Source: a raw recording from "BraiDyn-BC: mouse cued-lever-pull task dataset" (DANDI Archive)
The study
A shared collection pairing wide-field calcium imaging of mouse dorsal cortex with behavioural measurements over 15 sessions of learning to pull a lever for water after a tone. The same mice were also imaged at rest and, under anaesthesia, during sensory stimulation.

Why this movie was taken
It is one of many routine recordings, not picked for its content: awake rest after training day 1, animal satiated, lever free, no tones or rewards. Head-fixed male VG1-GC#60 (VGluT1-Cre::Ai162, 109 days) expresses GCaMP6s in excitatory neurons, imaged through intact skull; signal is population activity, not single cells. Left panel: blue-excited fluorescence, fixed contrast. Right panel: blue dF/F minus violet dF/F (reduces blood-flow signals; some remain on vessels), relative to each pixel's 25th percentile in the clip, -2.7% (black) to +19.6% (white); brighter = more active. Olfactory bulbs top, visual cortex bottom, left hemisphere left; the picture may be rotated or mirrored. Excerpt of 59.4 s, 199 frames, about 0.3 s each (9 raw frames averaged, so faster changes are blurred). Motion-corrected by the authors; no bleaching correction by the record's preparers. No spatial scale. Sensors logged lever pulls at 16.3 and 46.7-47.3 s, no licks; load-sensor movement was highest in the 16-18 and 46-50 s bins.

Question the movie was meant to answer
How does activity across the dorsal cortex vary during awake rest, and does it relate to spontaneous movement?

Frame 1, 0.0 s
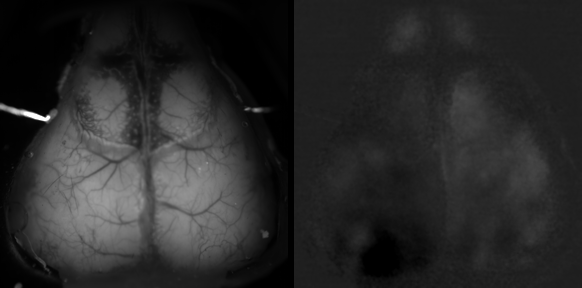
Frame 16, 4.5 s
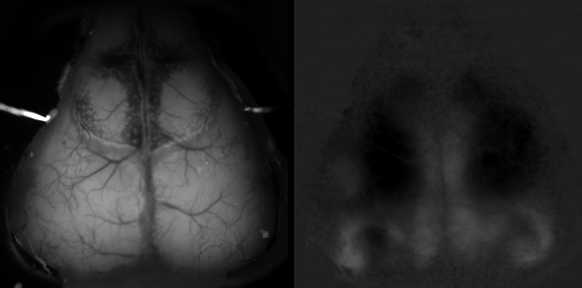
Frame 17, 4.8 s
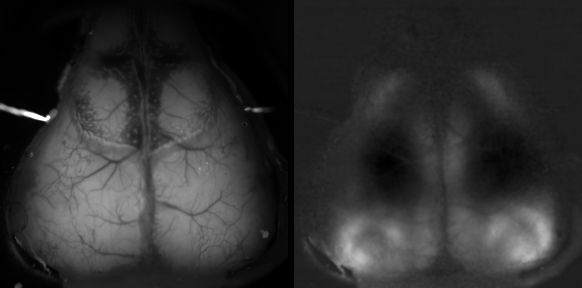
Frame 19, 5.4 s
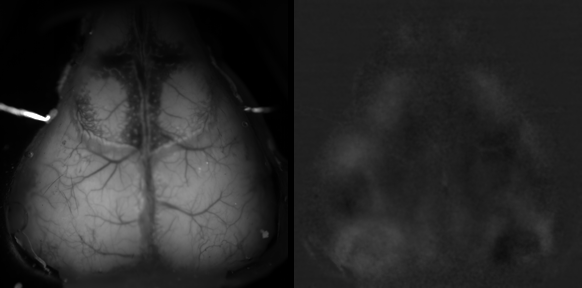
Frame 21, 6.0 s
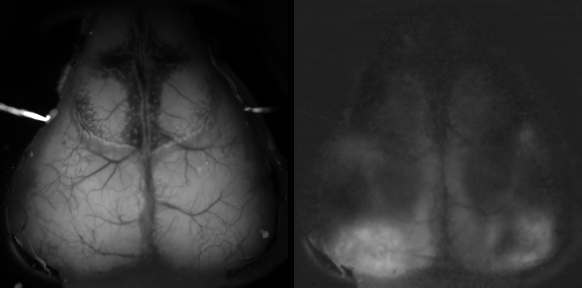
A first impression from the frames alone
Deep visual lulls recur every few seconds in an awake mouse and often involve one hemisphere at a time. Seen in frames: compact areas fall far below baseline on the left (0.0, 18.6, 28.8, 42.3 s), on the right (3.3, 8.1, 23.7 s) or on both sides (11.7, 30.6, 52.5 s), while neighbouring areas can stay active. The notes report similar dips before blood correction and a nearly flat violet reference for several of them. Established: most spontaneous cortical activity is bilateral, and local off-periods in awake animals have been linked to drowsiness or sleep pressure. Inference: each visual area may enter local down-states semi-independently, and a sated, resting mouse may be drowsy. After the bursts at 6-9 s and after the second movement the right side drops first, but after the first movement the left drops, so there is no fixed leading side.

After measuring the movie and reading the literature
Mouse visual areas sometimes go quiet separately
In one minute of a resting mouse, calcium activity in the visual areas dipped nine times, five times on one side only and three times on both, and the two sides still dipped together more than chance, which fits the known weaker left-right coupling of visual cortex; whether the cells fell silent or the mouse was drowsy was not tested.

What could not be tested comes first: no unit recording, EEG, pupil or retinotopic map was available, so silence, drowsiness, gaze and the label 'monocular V1' are all untested here.

What is seen: visual cortex of one resting mouse dipped in nine episodes in 59.4 s. Five were one-sided, three bilateral and one passed from left to right. The dips far exceed ROI noise and appear in blue fluorescence alone. In four of the five one-sided episodes the violet contribution is near zero; at 18.6 s it is not.

Several points count against the first reader. The purely one-sided episodes are the shallow ones (-1.3 to -2.3%), two of them a single frame; the bilateral ones reach -2.7 to -4.1%. At 52.5 s V1 is not below baseline. There is no rhythm and no episode after 42.6 s. The 25th-percentile baseline and positive skew make these troughs between bursts. Averaging and excerpting cannot create a left-right difference, but hide fast structure and prevent a rate estimate.

The sides are coupled. Lulls overlap in 15 frames against about 3.5 expected, and no local time shift matched the observed overlap in any of six movies. The largest rises are shared. At some settings the pre-movement excess is weak (p up to 0.098).

With identical mirrored ROIs, one-sided V1 lows are clear in four of five other movies and near absent in the fifth, so in three of four mice. Blue-only counts are lower in three of the four. Hindlimb, M2, retrosplenial and parietal regions rarely show them, but in the main movie a barrel region shows as many or more (16/33 against 11/32). V1 is therefore not uniquely asymmetric in this clip.

The pattern is not special to sated rest: the same mouse shows it on task days 3 and 8. Lulls do cluster in still bins, which would suit drowsiness, but published left-right neural coherence is higher in NREM than in awake rest (PMC7758068), in somatosensory cortex. Visual input remains open: recordings were in darkness with excitation light blocked, yet patterns inside V1 are structured. The authors' right-eye video could help.

The passages I searched in the source paper do not discuss this. Shimaoka and colleagues report that ongoing activity is largely bilateral but less so in monocular V1 (PMC6510533). What remains new is only the episode-level description in one minute of one mouse.

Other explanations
1. Local sleep-like down-states from drowsiness (about 0.12). For: 38 of 39 lull frames fall in the stiller bins; local OFF-periods can be induced in awake mice (abstracts). Against: the same mouse shows asymmetry and deeper dips on task day 8 (r 0.75, blue minimum -8.9%), though its lulls too favour still bins (29 of 34) and brief drowsiness in a task session is not excluded. Neural left-right coherence is higher in NREM than awake rest (PMC7758068; somatosensory cortex, so indirect). Silence is untestable in 0.3 s GCaMP6s averages.
2. Visual input: gaze, blink, stray excitation light (about 0.13 as main cause). For: ring-like and moving patterns in V1, sharp bilateral flashes. Against: darkness and light-blocking cement. Untested.
3. Residual blood signal (about 0.04). Against: dips in blue alone; difference near zero in 4 of 5 one-sided episodes. For: larger differences in the mixed and some bilateral episodes.
4. Display, averaging or excerpting (about 0.01 as the whole cause). It cannot create a left-right difference seen in both panels, but the 25th-percentile baseline forces some frames below zero, clipping hides depth, 9-frame averaging hides faster structure, and a 1-minute excerpt cannot give a rate.

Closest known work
Nearest: PMC6510533 (opened by passages). Wide-field voltage and calcium imaging in mice: ongoing activity largely bilateral without body movement, strongest near the midline, less bilateral in monocular V1 in all conditions. Same: weakly bilateral V1 on a bilateral background. Differs: reports correlations, not individual one-sided troughs; task or passive mice, not sated rest. Left as new: only the episode description (5 one-sided, 3 bilateral, 1 mixed).
PMC7758068 (opened by passages): head-fixed mice often sleep with open eyes; bilateral neural correlations highest in NREM, lowest awake. Differs: somatosensory cortex, LFP and blood volume.
PMC12632314, PMC4686423 (abstracts only): induced local OFF-periods or slow waves in awake mice.
PMC9534749 (abstract only): saccades bring non-visual input to mouse V1; a lead for the shared flashes.

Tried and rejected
Best-of-window homotopic correlation was too permissive (visual 0.81-0.97, HL 0.96-0.99). Motion or frame duplication rejected. Rhythm rejected. Threshold and ROI sweeps: overlap excess in all settings, p from 0 to 0.098. ROIs in the first cross-movie test were placed from dip and variance maps, so I repeated it with uniform mirrored ROIs. Circular shifts ignore slow shared state, so I added local shifts; these are only 18 correlated shifts, not a formal p value. Thresholds scale with each movie's display floor, so lull rates are not comparable between movies.

